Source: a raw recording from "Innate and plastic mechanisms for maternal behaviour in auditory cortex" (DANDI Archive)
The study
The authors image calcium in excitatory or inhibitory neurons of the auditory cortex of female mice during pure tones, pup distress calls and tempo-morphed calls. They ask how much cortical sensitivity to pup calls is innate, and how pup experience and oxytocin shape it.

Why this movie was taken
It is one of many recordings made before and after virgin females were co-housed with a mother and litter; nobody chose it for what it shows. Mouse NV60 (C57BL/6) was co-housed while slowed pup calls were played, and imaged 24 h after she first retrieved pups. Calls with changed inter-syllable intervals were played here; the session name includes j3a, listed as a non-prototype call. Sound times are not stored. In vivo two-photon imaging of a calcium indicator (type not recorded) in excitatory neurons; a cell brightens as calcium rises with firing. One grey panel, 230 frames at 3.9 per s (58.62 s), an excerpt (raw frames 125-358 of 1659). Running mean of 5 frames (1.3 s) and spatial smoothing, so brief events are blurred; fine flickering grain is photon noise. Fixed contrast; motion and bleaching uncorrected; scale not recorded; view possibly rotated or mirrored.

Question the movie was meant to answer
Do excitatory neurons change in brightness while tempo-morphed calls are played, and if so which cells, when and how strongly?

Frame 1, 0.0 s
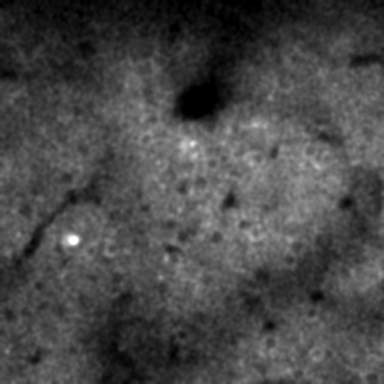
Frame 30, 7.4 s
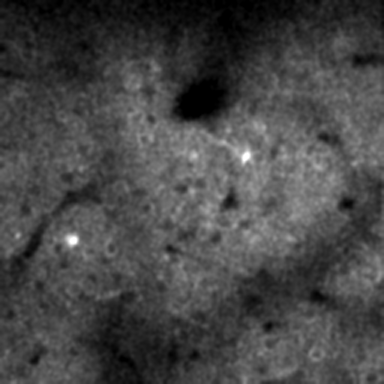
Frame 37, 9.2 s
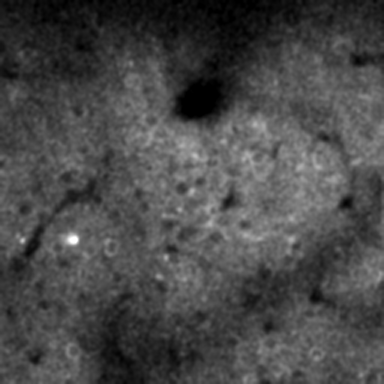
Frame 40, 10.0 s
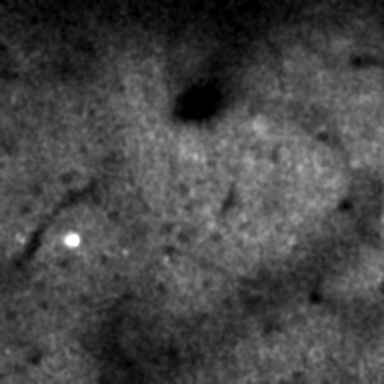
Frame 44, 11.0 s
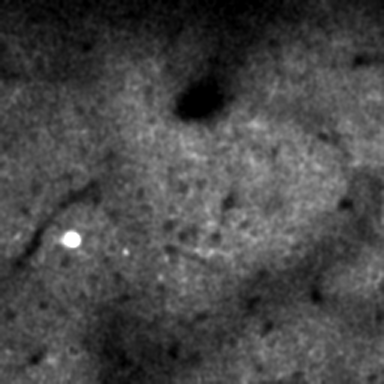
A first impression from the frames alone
Cortical shifts, and perhaps firing, may follow a hidden rhythm of about 4 s. Seen: vessel profiles show that shifts begin near 1.5, 9.5, 13.6, 18.7, 22, 34, 38, 42, 50, 53 and 57 s. Most of these fall close to multiples of 4 s counted from about 2 s. Several empty slots of that grid contain activity without a clear fast shift: the neuron below the large vessel near 6 s, a neurite near 25-26 s and the soma near 30 s. The shift-linked events near 10, 14 and 50 s also fit. The notes treat shifts without flashes and flashes without shifts as evidence against a common cause, but one regular external drive could sometimes move the animal and sometimes fire different cells. Inference: repeated call playback is the attractive candidate, because sound times are missing. Self-paced movement, breathing aliased by the slow frame rate, or slow vasomotion are rivals. The period was chosen after seeing the times, the onsets are estimates blurred by 1.3 s averaging, and the 18.7 s shift and 20 s flash fit poorly.

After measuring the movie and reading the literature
Brief brain jolts roughly every four seconds
In one minute of imaging of one mouse, ten of eleven brief brain jolts fell within half a second of a loose four-second beat, but what causes them is unknown, cell flashes were not shown to follow the beat, and the five other recordings opened neither repeat it clearly nor, in most cases, rule it out.

What cannot be tested comes first: without sound times or a view of the animal, neither playback nor self-paced movement can be shown as the cause.

What is seen is movement. The whole field dips repeatedly, with no duplicated frames. The dips look about 1.3 s wide because each frame averages five. Undoing this leaves eleven jolts of 2-4 raw frames. Ten of eleven fall within 0.5 s of a 4.00 s beat (R 0.85, p 0.011 after scanning periods); the one at 19.2 s is 0.87 s late. Dropping any one jolt hardly moves the period. Filtering did not make this: random jolts put through the same averaging and detection reached that R in 2.0% of 255 runs and never near 4 s.

The evidence is still modest. Significance runs from 0.012 to 0.59 as the size threshold changes, and small jolts left out mostly lie off the beat. The reader's own times give 0.085. A period fitted on half the jolts does not predict the rest (p 0.29-0.60), though with the period set at 4 s both halves share a phase; that period came from the same trace. A one-minute excerpt allows at most fifteen cycles.

A strict clock fits poorly. Synthetic 4 s trains return a spread of 0.07 s, the real jolts 0.36 s. Variable trials or unequal calls remain possible.

The firing half of the idea is unsupported rather than refuted. Thirteen flash epochs give R 0.32, p 0.23. Only four lie away from jolts, too few to test. If half the epochs were locked I would detect it 28% of the time. Field brightness has a 3.92 s peak that fails a scanned null (p 0.28) and covaries with displacement.

None of five other clips clearly repeats the train. Injecting such jolts shows that only one, rec_15981165, truly lacks it; in rec_15981147, the same mouse at baseline, five jolts cannot exclude it.

The nearest paper I opened, PMC13326863, images spontaneous and tone-triggered twitches in mouse auditory cortex. PMC8802326 warns of such fidgets. Only the loose spacing in one clip is new. The source paper could not be opened.

I put self-paced or chance-regular twitches at 65% and playback-triggered twitches at 25%. Jolt times in all 1659 raw frames, set against the stimulus log, would decide.

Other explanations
1) Playback-triggered twitches, about 25%. For: sounds evoke twitches in mice (PMC13326863, PMC9905016); near-regular spacing; phase shared by halves at 4 s. Against: 0.36 s spread, published whisking latency only 67-100 ms; no significant locking in jolt-free stretches, though that test is weak. Jittered trials or calls of unequal length would rescue it. Test needed: playback log; cannot be run.
2) Breathing aliased by 3.9 Hz sampling, about 4%. For: a rate near the frame rate would alias to a slow period. Against: separate short pulses with empty slots. Test needed: breathing record; cannot be run.
3) Vasomotion, about 3%. For: vessel dark area has a nominal 4.0 s peak. Against: scanned p 0.84, p 0.22 in the 4 s band; jolts last under about 1 s.
4) Scanner or processing, about 3%. For: the 1.3 s dip width comes from the running mean. Against: no duplicated frames; random jolts through the same filter and detector did not give a 4 s beat.

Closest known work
Nearest: PMC13326863 (opened in passages). Same: mouse auditory cortex imaging; brief whole-body twitches, spontaneous or tone-triggered; 6.3% of 6,359 neurons modulated by spontaneous whisking. Differs: movement and sound times measured; no 4 s rhythm in the passages read. Left as new: only a loose 4 s spacing in one clip, cause unknown.
PMC9905016 (opened in passages): sounds evoke small stereotyped movements that predict V1 activity; different area, sounds known.
PMC8802326 (opened in passages): fidgets and twitches can be mistaken for vasomotion; no 4 s interval in the passages read.
PMC8387235 (opened in passages): related co-housing study; no call interval for this recording in the passages read.

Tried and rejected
Unsigned displacement threshold counted rebounds as onsets: best R 0.41, p 0.93. I replaced it with signed steps (p 0.010-0.20) and deconvolution after seeing the trace, so p values are optimistic. Brightness rhythm failed the scanned null; its peaks taken as events gave p 0.93, its troughs 0.098. Adding the reader's activity times gave p 0.023, but they were picked to fit. Jolt-triggered brightness is contaminated by displacement, and four assumed empty slots had a different time course. Brightness in jolt-free stretches ranked p 0.59. Tile coherence first failed (nan), then computed. My first report treated all five other movies as lacking the rhythm; injection supports that for one. It also said flashes away from jolts do not match; with 4 epochs that is untested rather than refuted.

